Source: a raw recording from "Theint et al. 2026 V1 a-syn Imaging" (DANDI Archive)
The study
Lewy body dementias involve alpha-synuclein aggregates in cortical neurons and impaired visual perception. The authors inject mouse primary visual cortex (V1) with alpha-synuclein pre-formed fibrils, which seed aggregates, or a control solution, and image awake mice through a cranial window over the following months.

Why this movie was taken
It is one of many recordings collected to compare spontaneous and visually evoked activity. Mouse 967 (Thy1-jRGECO1a), awake and head-fixed, faces a black screen 5 months after injection; no stimulus is given. The file does not say whether it received fibrils or control. Two-photon imaging of upper-layer V1; jRGECO1a brightens in neurons and their processes when they fire and does not report aggregates. Left: fluorescence, fixed contrast. Right: same field, dF/F against each pixel's 30th percentile in this clip, black 0% to white +98%; faint flickering grain is photon noise. Pixels 1.1 µm, each panel about 410 µm wide. 150 frames, 0.4 s apart (four 10 Hz raw frames averaged), 0 to 59.6 s, excerpted from a 3000-frame recording, so brief events are blurred. Rigidly aligned and smoothed; motion in depth and bleaching are uncorrected. It may be uneventful.

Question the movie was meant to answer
How active are V1 neurons without visual stimulation, which ones brighten, when, and how are these events distributed across the field?

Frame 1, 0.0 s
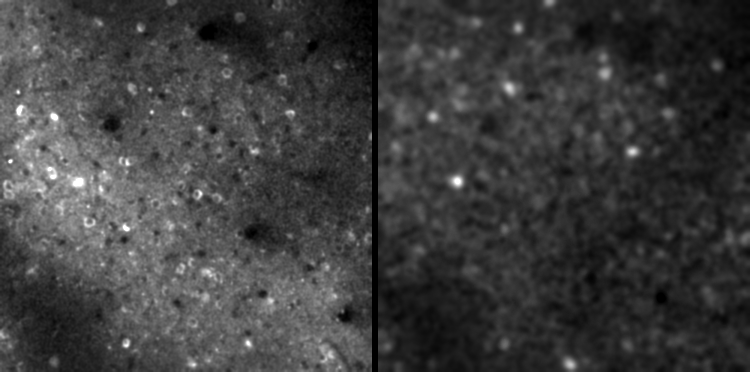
The tissue is upper-layer V1 in an awake mouse, a network of excitatory pyramidal neurons embedded in a felt of dendrites and axons. Thy1 drives jRGECO1a mainly in these pyramidal cells. Spikes open voltage-gated calcium channels, and the sensor brightens quickly, then fades over several hundred milliseconds as calcium is cleared. Many somata appear as rings because the sensor is largely kept out of the nucleus. The diffuse glow between them is neuropil, and the larger dark patches are probably blood vessels or their shadows.

With only a black screen to face, V1 is driven by recurrent cortical input, residual thalamic input and the animal's arousal or movement. The recording asks how much firing this produces; in other work, alpha-synuclein aggregates have been linked to altered excitability, but this animal's treatment is unknown.

At this moment activity is sparse. A handful of scattered neurons stand well above their own baselines, most strongly one bright, filled soma on the left, and each matches a cell body in the raw image. Most other labelled somata are near baseline, and the neuropil is only slightly raised, mainly in the upper field. A single frame cannot tell whether these cells just fired or are decaying from earlier spikes.

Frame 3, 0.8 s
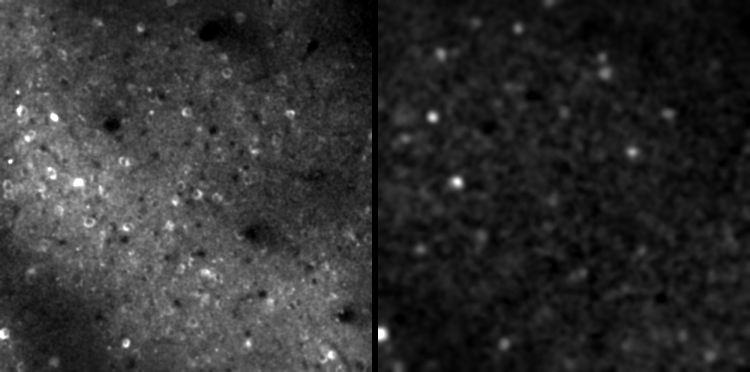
V1 neurons fire asynchronously here, each soma following its own calcium time course. A neuron in the upper left quarter and another at the bottom margin fade mostly within 0.4 s, so they were clearing calcium from earlier spikes. Three somata in the upper right instead peak at 0.4 s and dim by 0.8 s, consistent with short bursts followed by calcium extrusion and buffering. A soma at the lower left edge goes from near baseline to among the brightest by 0.8 s, and one on the left also strengthens. The strongest left-hand neuron stays high throughout, which fits repeated firing better than a single decaying transient.

The neuropil also dims by about 5% between 0.4 and 0.8 s as these individual cells rise and fall. Small static puncta in the same field keep their brightness, so a loss of focus or light is unlikely; probably the shared axonal and dendritic drive of a preceding, more active moment is waning. The near-coincident peaks may reflect common input, but three cells are too few to establish that.

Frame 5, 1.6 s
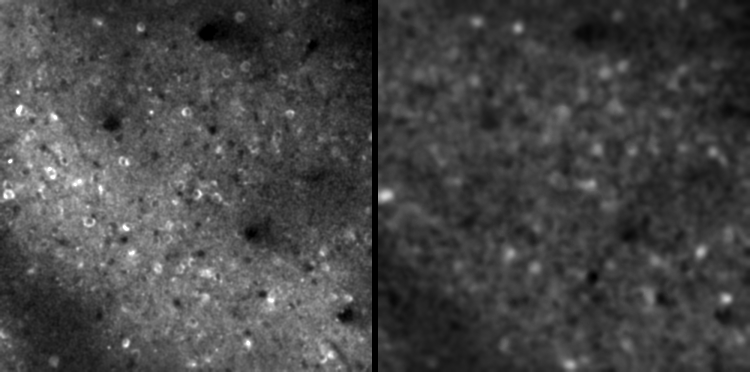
The network moves from a few strongly active neurons on a quiet background to weaker, more widespread activation. Neuropil calcium rises over two successive frames, first most clearly in the upper left and then across most of the field, sparing the vessel shadows and the dim lower-left corner. Because neuropil pools signal from many axons and dendrites, this probably reflects a shared rise in synaptic drive, perhaps with arousal or movement, neither of which is shown.

The active set also turns over. The two strong left-hand neurons and the one at the lower-left edge lose most of their signal by 1.2 s, consistent with firing stopping and calcium being cleared. By 1.6 s a different soma at the left edge is bright, with modest new signals scattered through the centre, lower right and bottom margin, not in one cluster. Paired bright and dark spots near small vessels suggest some tissue movement, so part of this near-simultaneous turnover may be a depth shift.

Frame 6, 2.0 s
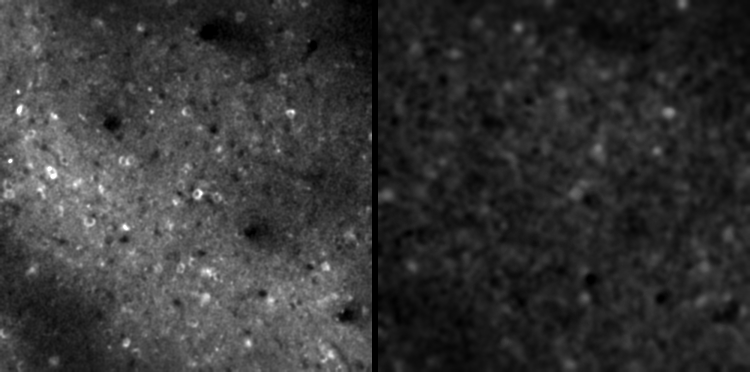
The shared activation at 1.6 s does not last. Within one 0.4 s step, the field as a whole dims by about 8% as neuropil calcium falls almost everywhere, and most of the recently bright neurons fall with it: the left-edge soma keeps only a weak residue, and those in the lower centre, lower right and at the bottom margin drop to near baseline. A brief shared volley of synaptic input has probably ended and calcium is being cleared, quickly but plausibly for jRGECO1a, whose signal in mouse V1 halves in about 0.4 s (PMC4846379).

The change is not purely a shutdown, because a ring-shaped soma in the upper right brightens against the trend, consistent with new spiking of its own.

Many dim ring-shaped somata also become less distinct in the raw image, so a small focal change may affect weak cells. The field-wide fall itself is harder to blame on focus or light, because small static puncta barely change across the step. That supports the earlier inference of a shared rise in neuropil calcium, although what drove it is not shown.

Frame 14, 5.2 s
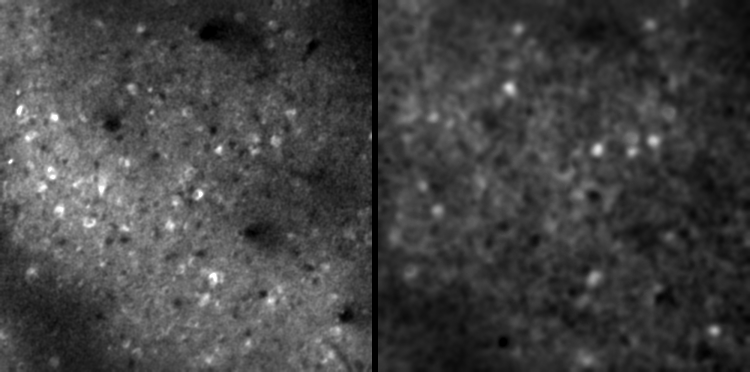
The network passes through a near-silent lull, then recruits scattered neurons together. Different somata brighten briefly at 2.4 and 3.2 s, and by 3.6 s almost all of them, and the neuropil, are near baseline. A central soma then climbs through 4.0 s. By 4.8 s it is joined by strong signals in the upper left, on the left and in an upper-right group, with neuropil raised across much of the field. Widely separated cells rising together suggests shared drive, perhaps recurrent excitation or an arousal change.

At 5.2 s the event is unravelling cell by cell. The upper-left and left somata and two of the upper-right group are dimming as calcium is cleared, while a third in that group and a lower-central soma strengthen, so firing is not locked to one volley. Neuropil stays high, suggesting that input persists. The imaged plane has been shifting since about 4.4 s: the ring pattern changes and static puncta dim, so the recruitment and the central cell's abrupt loss, with a dark spot beside it, may be partly movement. The neuropil rises while those puncta dim, which is the opposite of what defocus alone would do, and the strong, filled somata at 4.8 s remain good evidence of spiking.

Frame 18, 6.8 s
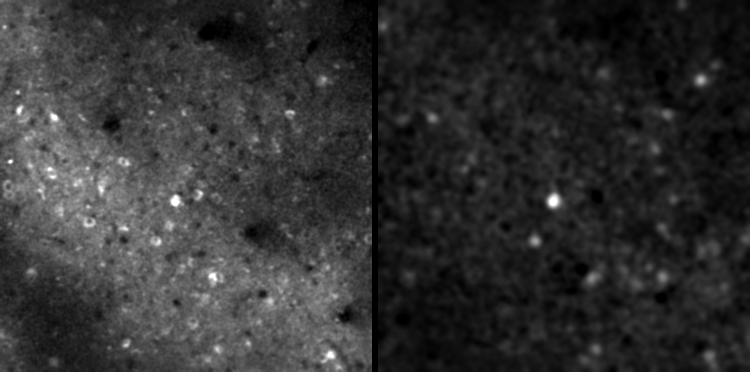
The shared activation dissolves into a relay of individually timed neurons, and by 6.8 s the neuropil has settled, with a smaller rebound in the upper left at 6.0 s. The upper-left and left somata and the upper-right group largely clear by 6.0 s. Meanwhile the lower-central neuron dips slightly at 5.6 s, peaks at 6.0 s and then declines, while a lower-right soma is active for only about two frames. In the upper right, one neuron bright at 6.0 and 6.4 s fades as a close neighbour brightens.

The clearest event is a central soma that is faint at 6.4 s and intensely bright and filled at 6.8 s, fitting a strong spike burst. It peaks while the neuropil is quiet, so this firing does not need a field-wide rise in input; local synapses or its own excitability could drive it. The imaged plane is still displaced, so weaker turnover among dim somata may include focal shifts, but one cell brightening this strongly against a dimming field is hard to explain by movement alone.

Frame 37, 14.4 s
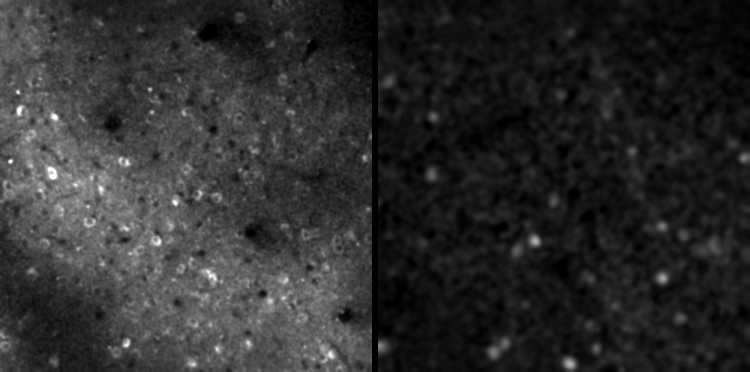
V1 keeps firing through a small, changing set of neurons, some of which return repeatedly. The central neuron dips at 7.2 s, rebounds at 7.6 s and has cleared by 8.0 s, when the field is nearly quiet; the same soma brightens again, less strongly, at 9.2 s, so it fires in separate episodes.

By 9.2 s a soma right of centre and one near the lower-right corner are intensely bright. The first stays strong from 9.2 to 12.0 s and declines to a faint signal at 13.2 s, too long for a single brief jRGECO1a transient and more consistent with repeated spiking. A second right-hand soma bursts at 10.8 to 11.2 s and again at 13.6 s. A lower-right soma is active in several frames, including 14.4 s, and a bottom-margin soma from 10.4 s onward, perhaps reflecting stronger local input or higher excitability.

Neuropil rises in the upper left at 10.4 s and modestly more widely at 13.2 s, when few somata are strong. Such background activity therefore poorly predicts which cells fire.

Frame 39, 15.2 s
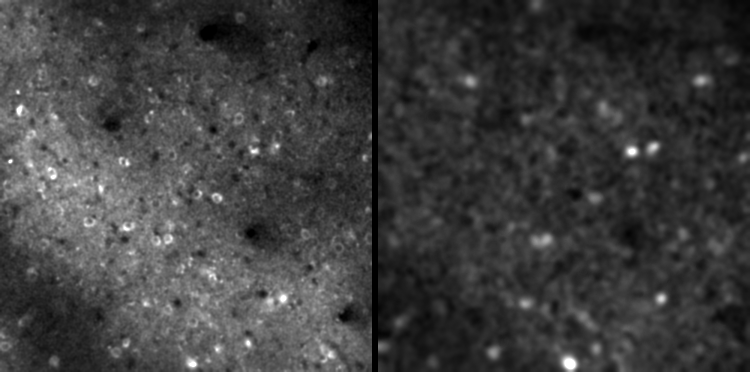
V1 goes from a few locally active neurons to a broader rise, with cells firing before the background does. Two neighbouring somata toward the upper right lead, about 25 µm apart. The left one is the neuron right of centre that fired from 9.2 s; faint at 14.4 s, it is bright again by 14.8 s while the neuropil is still near baseline. Its neighbour starts more weakly, and both are stronger at 15.2 s. Their overlapping rise fits shared local input or a synaptic connection, though two cells cannot distinguish these, and the left one fired for several seconds earlier without this partner. In the lower right, the previously active soma fades as another just below it brightens, and the bottom-margin neuron intensifies, consistent with renewed spiking.

At 15.2 s neuropil calcium rises across most of the field, the whole image brightening by about 10%, and weaker somata appear in the upper left, upper right and centre, perhaps reflecting shared synaptic drive. Several rings become sharper, including a second one beside the central neuron, so a small focal shift may affect the weak somata. It does not readily explain the background rise, because static puncta do not brighten with it.

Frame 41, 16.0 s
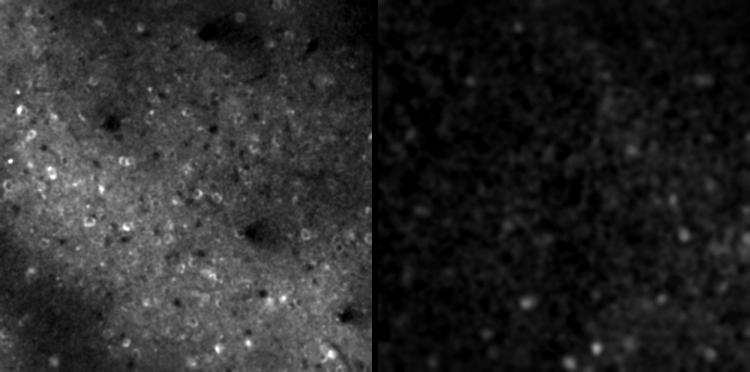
The broad activation ends in two steps, with individual neurons falling silent before the background does. By 15.6 s the right-hand cell of the upper-right pair has lost nearly all its signal while its neighbour stays bright and the neuropil is still raised. The two therefore started together but did not stop together, which argues against a single shared volley driving both throughout. The bottom-margin neuron also declines progressively, consistent with spiking ending and calcium being cleared.

By 16.0 s neuropil calcium falls abruptly, the field dimming by about 9%, most completely across its upper and left parts and hardly at all in the lower-right corner. The left member of the pair is nearly at baseline. This regional pattern, with static puncta unchanged, favours waning synaptic drive over a loss of light or focus. The paired central rings fade while different rings appear at the left edge and right of centre, so a small depth shift may still alter individual dim cells. A lower-right soma near the bottom margin strengthens against the falling background, possibly through new firing, though focus could also explain it.

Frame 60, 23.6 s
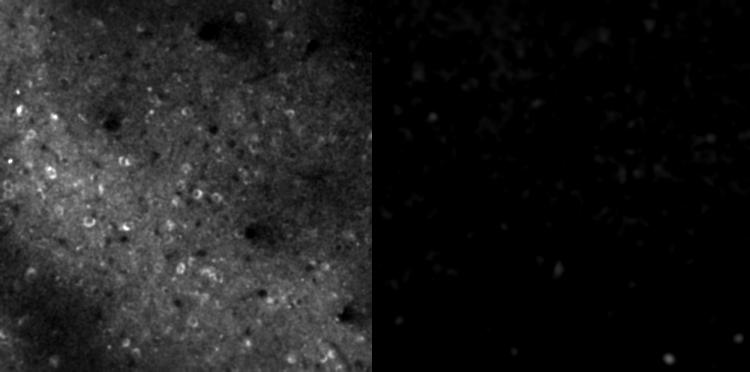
V1 keeps up sparse, rotating activity, then falls to its quietest state so far. At 17.2 s a bottom-margin neuron already active at 16.0 s stands out and a lower-central soma brightens. Both are near baseline by 18.4 s, consistent with bursts ending and calcium being cleared. At 18.8 s neuropil rises broadly for one frame, and a different lower-central soma becomes intensely bright and filled, staying so through 19.6 s. At 20.0 s a scattered set is active, led by a soma on the left, with little rise in neuropil.

The strongest event is an upper-right soma near the top margin, which more than doubles its fluorescence at 20.8 s and keeps only about a third of that signal 0.4 s later, fitting a single short burst. The right-hand of two neighbouring central somata is active over the same frames but for longer, from 20.8 to 21.6 s, and has nearly cleared by 22.0 s; its neighbour shows no comparable burst, so closeness does not guarantee co-firing. A bottom-margin soma farther left is moderately active around 21.2 and 22.4 to 22.8 s, perhaps through repeated spiking.

Between 23.2 and 23.6 s the field dims by about 11% and only a few weak somata remain. Static puncta do not dim and the pattern of rings does not change, so this is probably a real drop in neuropil calcium, from waning shared drive, and not a movement in depth or haemodynamic absorption.

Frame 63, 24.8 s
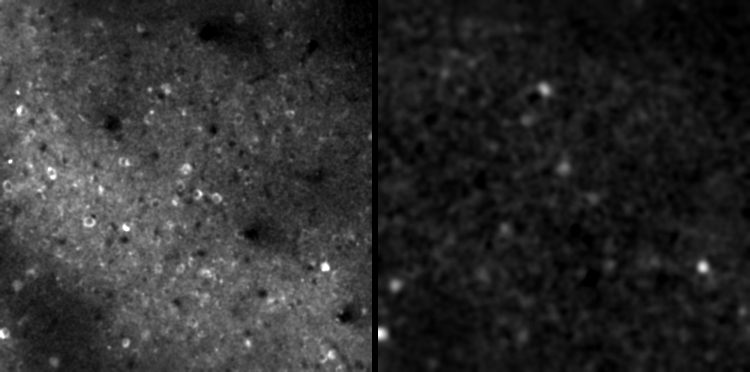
V1 falls almost completely silent, then restarts through a few widely separated neurons. The last clear signal, in a bottom-margin soma, is gone by 24.0 s, consistent with calcium clearance after its spiking stopped. At 24.4 s a soma in the upper centre and one at the lower-left edge are already bright, while a lower-right neuron is only beginning to rise. That neuron is intensely bright and filled by 24.8 s, which fits a spike burst building over two frames; the upper-centre and left-edge cells stay high, and a central soma and another near the left edge join more weakly.

Neuropil rises in patches at 24.4 s and almost everywhere by 24.8 s, about 15% above its level at 24.0 s, so shared synaptic drive or arousal may be helping to recruit these distant cells. The ring pattern is essentially the same in the dark and recovered frames, which makes a return from a depth shift an unlikely explanation. The lower-right burst is the best evidence of firing.

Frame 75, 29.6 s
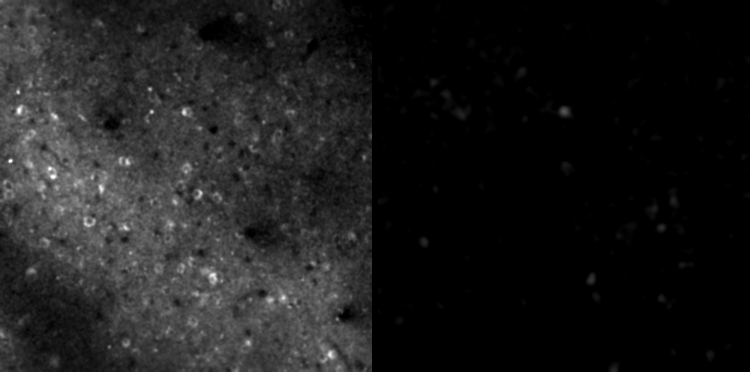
V1 neurons take turns firing, peak in a scattered volley, then fall abruptly quiet. The lower-right burst of 24.8 s has cleared by 25.6 s, when one central soma is intensely bright; its right-hand neighbour takes over at 26.0 s and a soma left of centre, beside a vessel, bursts at 26.4 s. The first central soma returns at 28.4 and 28.8 s. The soma between these two is bright from 27.6 to 28.4 s, overlapping that return at 28.4 s, so close neighbours sometimes alternate and sometimes co-fire.

A neuron in the lower-right corner fires hardest, strong from 27.2 to 28.4 s and fading at 28.8 s, which fits sustained spiking; a small spot beside it may be a proximal dendrite or a second cell. Neuropil jumps at 27.2 s as this volley begins, and recruitment is broadest at 28.0 and 28.4 s, especially among upper-left somata, when about 13 strong somata are active together against a typical three. The imaged plane shifts over the same frames, so some cells may have moved into view, but a similar shift at 4.4 to 7 s did not make the brightest upper-left soma this bright, so spiking is the better reading. Movement or arousal could underlie both.

By 29.6 s nearly all somata are quiet and the field is about 10% dimmer than at 28.8 s. The tissue has by then returned to its usual plane and static puncta have not dimmed, so the fall probably reflects ending neuropil activity, although the return also removes some cells from view.

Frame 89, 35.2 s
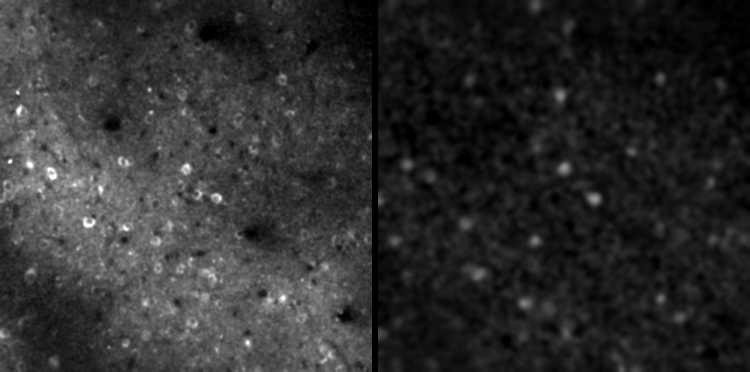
V1 recovers from the quiet state at 29.6 s through a relay of single neurons, then shifts to weak, widely shared activation. At 30.4 s neuropil rises mainly in the upper-right half, while a lower-right soma is intensely bright and filled. That cell stays strong to about 31.2 s, fades through 32 s, is near baseline at 33.2 s and brightens again at 34.4 s, so it probably fires in two separate episodes. A bottom-margin soma stays strong from 31.6 to 33.2 s, which fits repeated spiking. An upper-left soma is moderately bright from 32.0 to 32.8 s, a right-edge soma bursts at 32.4 to 32.8 s, one in the upper right peaks at 33.2 s and the soma right of centre that fired repeatedly earlier returns at 33.6 s. All do so against quiet neuropil, so firing again needs no field-wide rise.

By 35.2 s neuropil is raised almost everywhere, and several somata brighten moderately, led by two central cells and one in the upper centre. Shared synaptic drive or arousal could recruit them. The overall pattern of static structure is stable across this rise and static puncta do not brighten with it, so a focal shift is not needed to explain it. The earlier isolated bursts remain the firmest evidence of spiking.

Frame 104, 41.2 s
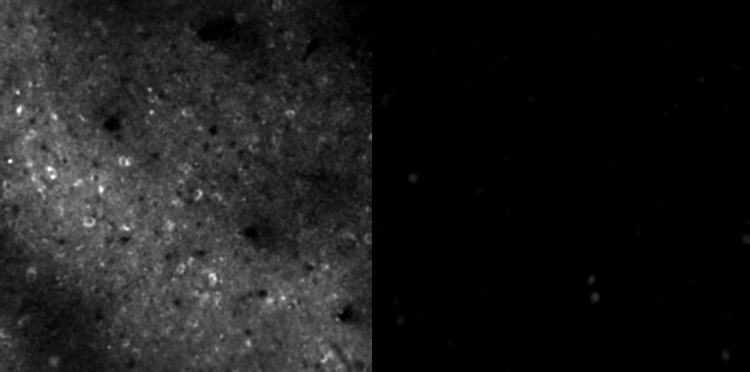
V1 returns from weak, shared activation to single-cell bursts, then falls to one of its quietest states. The clearest event is in the upper right, where a soma only moderate at 35.2 s is the strongest cell at 36.0 s, more than doubles its fluorescence at 36.4 s and is faint by 37.2 s, fitting a strong burst that builds over two frames and clears within about 0.8 s. Neuropil is still raised at its peak and near baseline by 37.2 s. The right-hand central neuron dims at 36.0 s and recovers at 37.2 to 37.6 s against that quiet background, which suggests renewed spiking.

A left-hand soma is then intensely bright and filled at 38.4 s and only a faint residue at 39.2 s, consistent with a short burst and rapid calcium clearance. A neighbour is active with it, perhaps through shared local input. Neuropil rises broadly at 40.0 s with just one fairly bright soma, at the left edge, again separating background from strong somatic firing; fine structure changes for this single frame, so the edge soma could partly be movement.

By 41.2 s no soma is strongly active, and the field has dimmed by a further 6% since 40.8 s. The ring pattern and static puncta are otherwise steady, so this lull is probably a real drop in activity. The display makes it look deeper than it is, because the whole recording has been slowly dimming beneath a fixed baseline.

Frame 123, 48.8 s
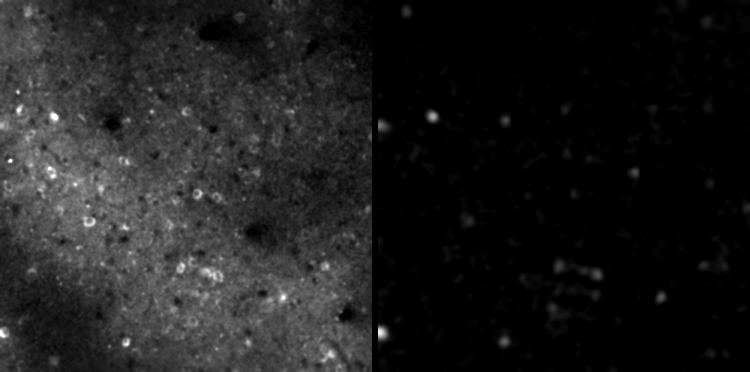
V1 moves from near-silence through weak, diffuse activation and a second lull, then back to firing in a few dispersed neurons. Neuropil calcium rises first in the lower field at 42.4 s and more on the right by 43.2 to 43.6 s. One lower-central soma is intensely bright at 42.8 s alone, a single short burst, while other somata stay moderate. By 44.8 s all have collapsed, so any shared input recruited few strong bursts.

From 45.2 s individual cells take over. One bottom-margin soma and one in the lower right are active at 46.4, 47.6 and 48.8 s, too long for a single brief transient and probably reflecting repeated spiking. An upper-centre soma fires at 47.2 s. At 48.0 s the lower-left-edge neuron, weak at 47.6 s, and a second lower-right soma are both intense; the edge cell then declines slowly while an upper-left soma, moderate at 46.4 s and weak at 47.6 s, builds to its peak at 48.8 s. These cells follow one another while the neuropil stays quiet, so a field-wide rise is not needed.

The lower-central cluster is less trustworthy: its rings change arrangement and streaky signals appear at 48.8 s, so tissue movement probably contributes.

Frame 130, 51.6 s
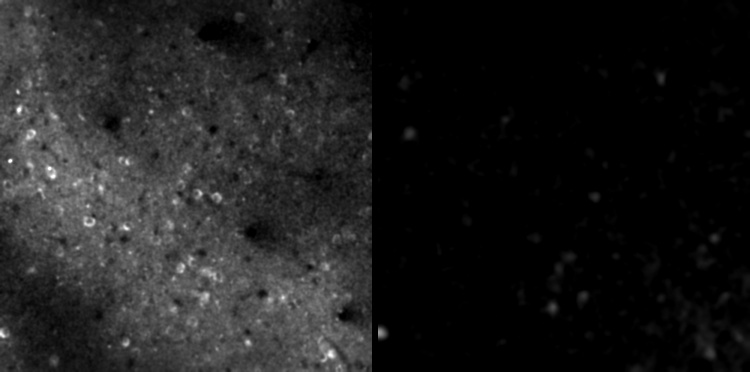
V1 passes from a brief, broad activation into another lull, broken by one strongly active neuron at the edge. The right-hand central soma rises at 49.2 s and is intensely bright and filled at 49.6 s, fitting a spike burst building over two frames. Neuropil rises with it, and somata in the upper centre and left of centre join at 49.6 s, perhaps through shared synaptic drive. By 50.4 s all three have largely cleared, leaving weak neuropil signal and two moderate somata in the lower field.

The lower-left-edge neuron dims at 49.2 s, then is intensely bright at 50.8 and 51.2 s against quiet neuropil, and fades by 51.6 s. Renewed spiking is likely, but the central and lower rings change together over the same frames, so movement may exaggerate its gap and return. The upper-left neuron stays quiet when a ring pattern like that at 48.8 s reappears, which suggests its burst truly ended. At 51.6 s only faint, local neuropil activity begins in the lower-right corner.

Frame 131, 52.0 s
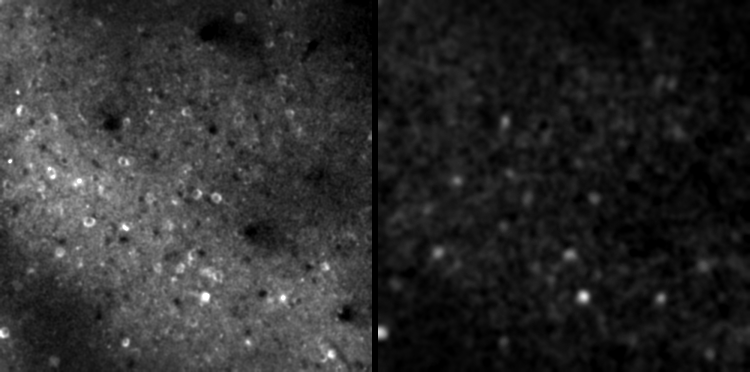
V1 leaves the lull as a few dispersed neurons fire while neuropil calcium jumps, the field brightening by about 13% in one 0.4 s step. The clearest somatic case is a lower-central soma that is faint at 51.6 s and intensely bright and filled at 52.0 s, which fits a spike burst begun within that step. A lower-right soma, one toward the lower left, another left of centre and one in the upper left quarter brighten more moderately, and the lower-left-edge neuron recovers slightly instead of continuing to decay, perhaps through a few new spikes.

These cells are far apart, so shared synaptic drive or arousal could be recruiting them, although most somata stay near baseline. The faint activity in the lower-right corner at 51.6 s does not spread outward; the neuropil rise is strongest toward the upper left and weakest near that corner. This regional gradient, with static puncta brightening far less than the field, favours a genuine rise in neuropil calcium over a depth shift. A left-hand ring loses its signal as other rings sharpen, so small focal changes may still affect the weaker somata. The lower-central burst is the firmest evidence of firing.

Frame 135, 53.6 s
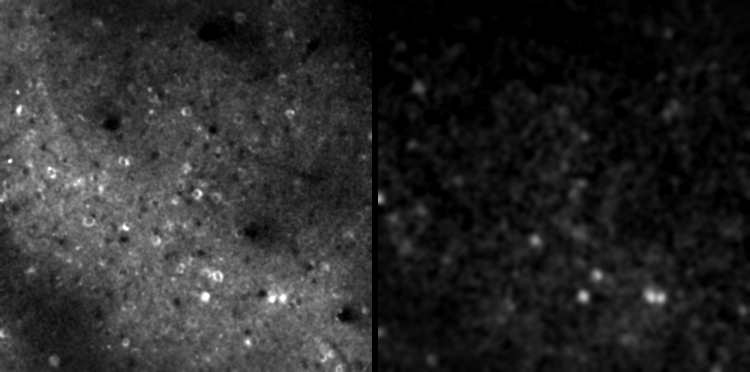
V1 neurons fire one after another while the shared neuropil signal ebbs, so the broad rise at 52.0 s gives way to a staggered sequence. A left-of-centre soma, moderate at 52.0 s, is intense at 52.4 s and faint by 52.8 s, fitting a brief burst and fast calcium clearance. A soma between it and the lower-central pair begins at 52.4 s, peaks at 52.8 s and declines more slowly, which suggests longer spiking or slower clearance. The lower-central neuron is strong from 52.0 to 52.8 s and an adjacent cell joins it at 52.4 s, perhaps through shared local input. At 52.8 s distant cells fire too, one in the upper right and one in the upper left, and a left-edge soma stays bright to 53.2 s.

At 53.2 s neuropil reaches its low for the interval and most active cells dim together. At 53.6 s the field brightens again by about 6%, mainly in its centre and lower half, and the lower-central pair partly recovers. Static puncta are steady through the dip and rebound, so a second, more regional wave of input is more likely than a passing movement or haemodynamic absorption. In the lower right, a newly bright soma appears beside one that had nearly faded, more likely reflecting new spiking in both.

